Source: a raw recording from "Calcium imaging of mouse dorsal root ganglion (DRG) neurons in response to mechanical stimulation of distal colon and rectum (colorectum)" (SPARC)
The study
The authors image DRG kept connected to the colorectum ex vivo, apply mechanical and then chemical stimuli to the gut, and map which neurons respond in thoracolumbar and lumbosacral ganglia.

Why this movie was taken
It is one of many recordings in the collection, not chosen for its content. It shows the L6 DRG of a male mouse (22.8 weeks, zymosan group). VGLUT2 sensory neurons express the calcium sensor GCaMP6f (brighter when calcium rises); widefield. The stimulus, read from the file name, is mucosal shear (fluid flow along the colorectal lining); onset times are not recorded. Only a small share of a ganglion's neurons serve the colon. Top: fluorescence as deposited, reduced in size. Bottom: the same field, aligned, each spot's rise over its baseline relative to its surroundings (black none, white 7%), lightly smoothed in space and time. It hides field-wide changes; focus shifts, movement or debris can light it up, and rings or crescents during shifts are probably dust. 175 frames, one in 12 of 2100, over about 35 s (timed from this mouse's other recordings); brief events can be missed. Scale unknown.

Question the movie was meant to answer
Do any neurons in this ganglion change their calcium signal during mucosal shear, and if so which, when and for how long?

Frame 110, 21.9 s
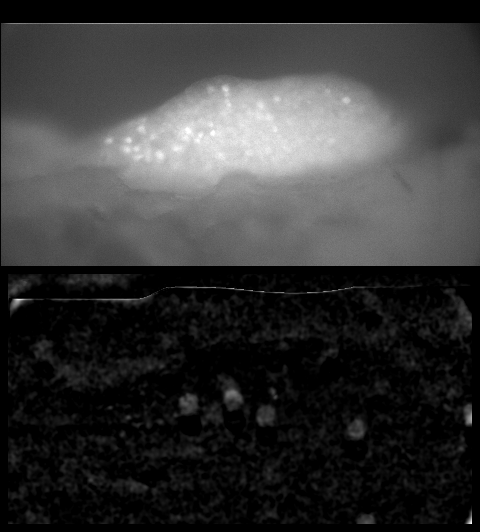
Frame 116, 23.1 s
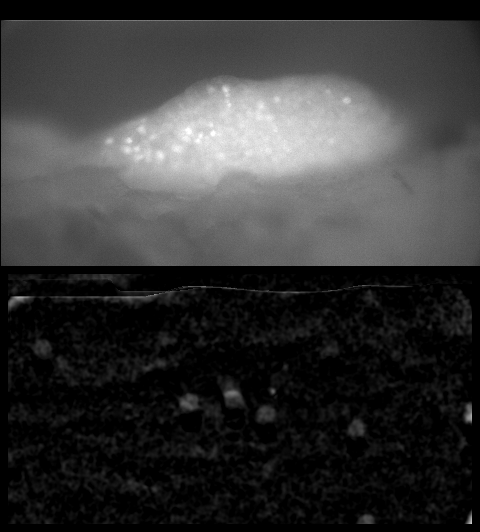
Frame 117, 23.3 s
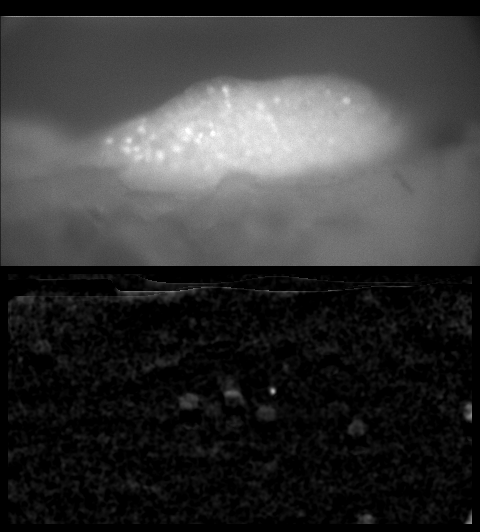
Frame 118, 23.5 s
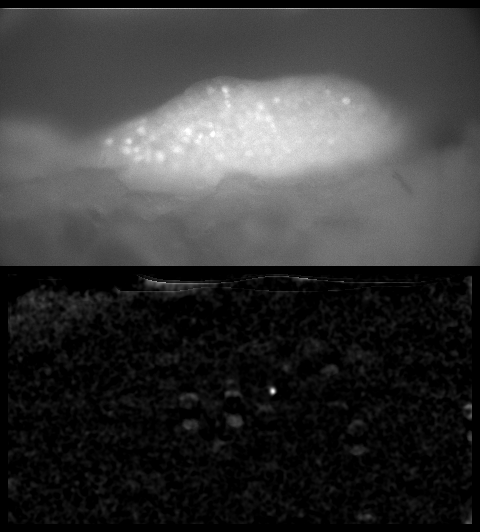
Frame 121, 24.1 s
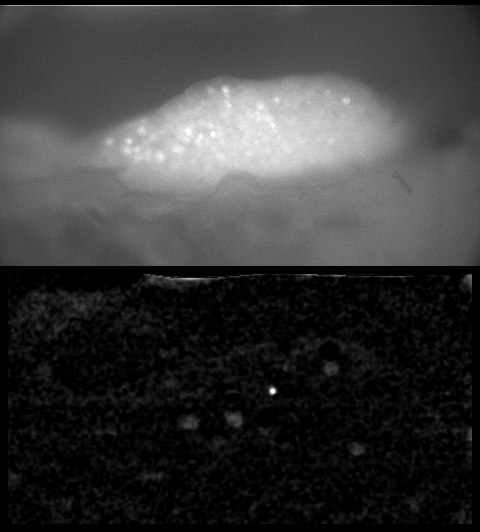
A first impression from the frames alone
Two neighbouring mid-ganglion neurons take turns: one fades as the other rises, and this repeats. Seen: the second soma switches on at 23.1-23.7 s as the first sinks to background. From 29.4 to 30.8 s the first strengthens while the second dims to about half. By 31-32 s the second recovers and the first loses about a third. The spots keep separate fixed places and have different kinetics, so two cells are likely. Inference: repeated opposite changes could reflect adjacent receptive fields on the mucosa, mutual influence through satellite glia or a transmitter released in the ganglion, or chance. Caveat: each spot is shown relative to its surroundings, so a bright neighbour could artificially lower the other's signal. One cell imaged at its soma and proximal axon is a less likely alternative.

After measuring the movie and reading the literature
Two neighbouring gut neurons do not alternate
Two sensory neurons lying side by side both became active in a recording of fluid flow through the gut, but only two of seven swings went in clearly opposite directions, and another recording shows only one of them reacting to gut stretch, so they look like two separately driven cells rather than cells taking turns.

What could not be tested comes first. Stimulus times, repeated shear trials, full-rate frames and blockers of cell coupling are missing, so this report can say whether two cells alternate here, not why they change.

Sensory neurons serving the colon are scattered thinly through the L6 ganglion, so two active neighbours invite the question whether they affect each other. The spots are real, 5.4 pixels apart and fixed. The lower cell, A, rises from 6.6 s to about 12% and stays active. The upper cell, B, gives a small burst at 21.7-22.3 s, then rises strongly at 23 s while A falls to 3.5%. Different spot shapes, half-pixel shifts and a template-free measure all show this, and 91 non-responding spots changed by 0.03 +/- 0.97%. Single spots moved by up to 2.4% downwards, so a part of A's fall may be optical.

It does not repeat consistently. Of B's seven large swings, A moved clearly the other way in two, the same way in two, and hardly at all in three. As B decays from 18% to 4%, A does not rebound. Correlation over the stated interval is -0.01. The test would have found strong reciprocal coupling, but missed one case in five when coupling explained a quarter of A's variance, so weak coupling remains possible. Two results lean the other way without reaching significance: r = -0.32 late in the movie, and 78% opposite steps against 43% by chance. Part of A's disappearance is display: the panel shows black at about 3.7%.

In the one same-plane distension recording, a spot lights within 0.19 pixels of A's expected place, mainly in the largest step, while B stays flat. Static spots changed little, and texture at B's place matches between movies. So the two are separate cells and differ in their response to stretch. That B is a shear-only mucosal afferent is inferred; spontaneous activity is not excluded. The source paper defines such classes, and the laboratory's earlier map, the nearest result that I opened, finds several classes spread through L6. Unlike neighbours are therefore expected, and only this pair's time course is left as new.

The 23 s hand-over coincides with an abrupt shift of the ganglion. Two other large shifts changed neither cell appreciably, so a gut event driving the cells in opposite directions rests on one of three shifts. Suppression through glia or transmitter is unlikely but untested; the ganglionic interactions found in print are cross-excitation and age-dependent dye coupling. My earlier comparison with distant cells is withdrawn: those cells are silent during the interval. The finding is ordinary.

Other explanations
These can overlap with the best explanation.
1. One mechanical event at frames 115-119 lowered A and raised B through opposite tuning: about 10%. For: A -4.7, B +14.3 across that shift. Against: 1 of 3 large shifts only (shift 9: A -0.1, B -0.1; shift 70: A +0.9, B +0.1), though it is the only one in the return direction; B's first burst (frames 109-112) precedes it. Needs stimulus times and repeats; cannot be run.
2. Mutual suppression through glia or transmitter: about 3%. Against: 2 of 7 swings the same way, 3 of 7 with A nearly flat; no rebound of A; r near 0. Weak coupling (below about 25% of A's variance) could be missed. Needs blockers; cannot be run.
3. Display or surround subtraction as the whole cause: about 3%. It makes A look fully off but does not create the fall.
4. Tissue shift or focus change: about 3%. Static spots as above; however single spots changed by up to 2.4% downwards, so part of A's 4.7% fall could be optical.
5. One cell seen at soma and axon: below 2%; B is silent while A reaches about 12% here and about 10% under distension.

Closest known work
PMC6513768 (opened, excerpts) is nearest: same preparation, 791 neurons, several classes spread through L6, so unlike neighbours are expected. Differs: no pairwise timing in the passages read. Left as new: only one pair's overlapping time courses.
PMC7991386 (opened): method and classes.
PMC4549732 (opened, excerpts): introduction cites cross-excitation in ganglia; opposite sign to suppression.
PMC9916822 (opened, excerpts): neuron-glia dye coupling 0 of 148 at 3 months, 3-23% at 8-24 months; this mouse is 22.8 weeks, between those ages.
PMC11017743 (opened, excerpts): spontaneous activity of DRG neurons under inflammation.
PMC5017920 (not openable; title only): coupled activation.

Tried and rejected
Surround subtraction creating the fall. Focus or registration as the whole cause. Soma plus axon. Comparison with distant cells: withdrawn, not like for like. Lagged coupling: about +0.7 at +16 frames and -0.75 at -20 frames in the short window; many lags and few bouts, not interpretable either way. Automatic neighbour pairs in five movies (r -0.67 to +0.96): many are dust or edges, not used. Kept frames are 0.2 s apart, so faster events are untested. Averaging: the bottom panel is smoothed, so the conclusions use the unsmoothed but size-reduced 8-bit top panel, with frame averages only for summaries.

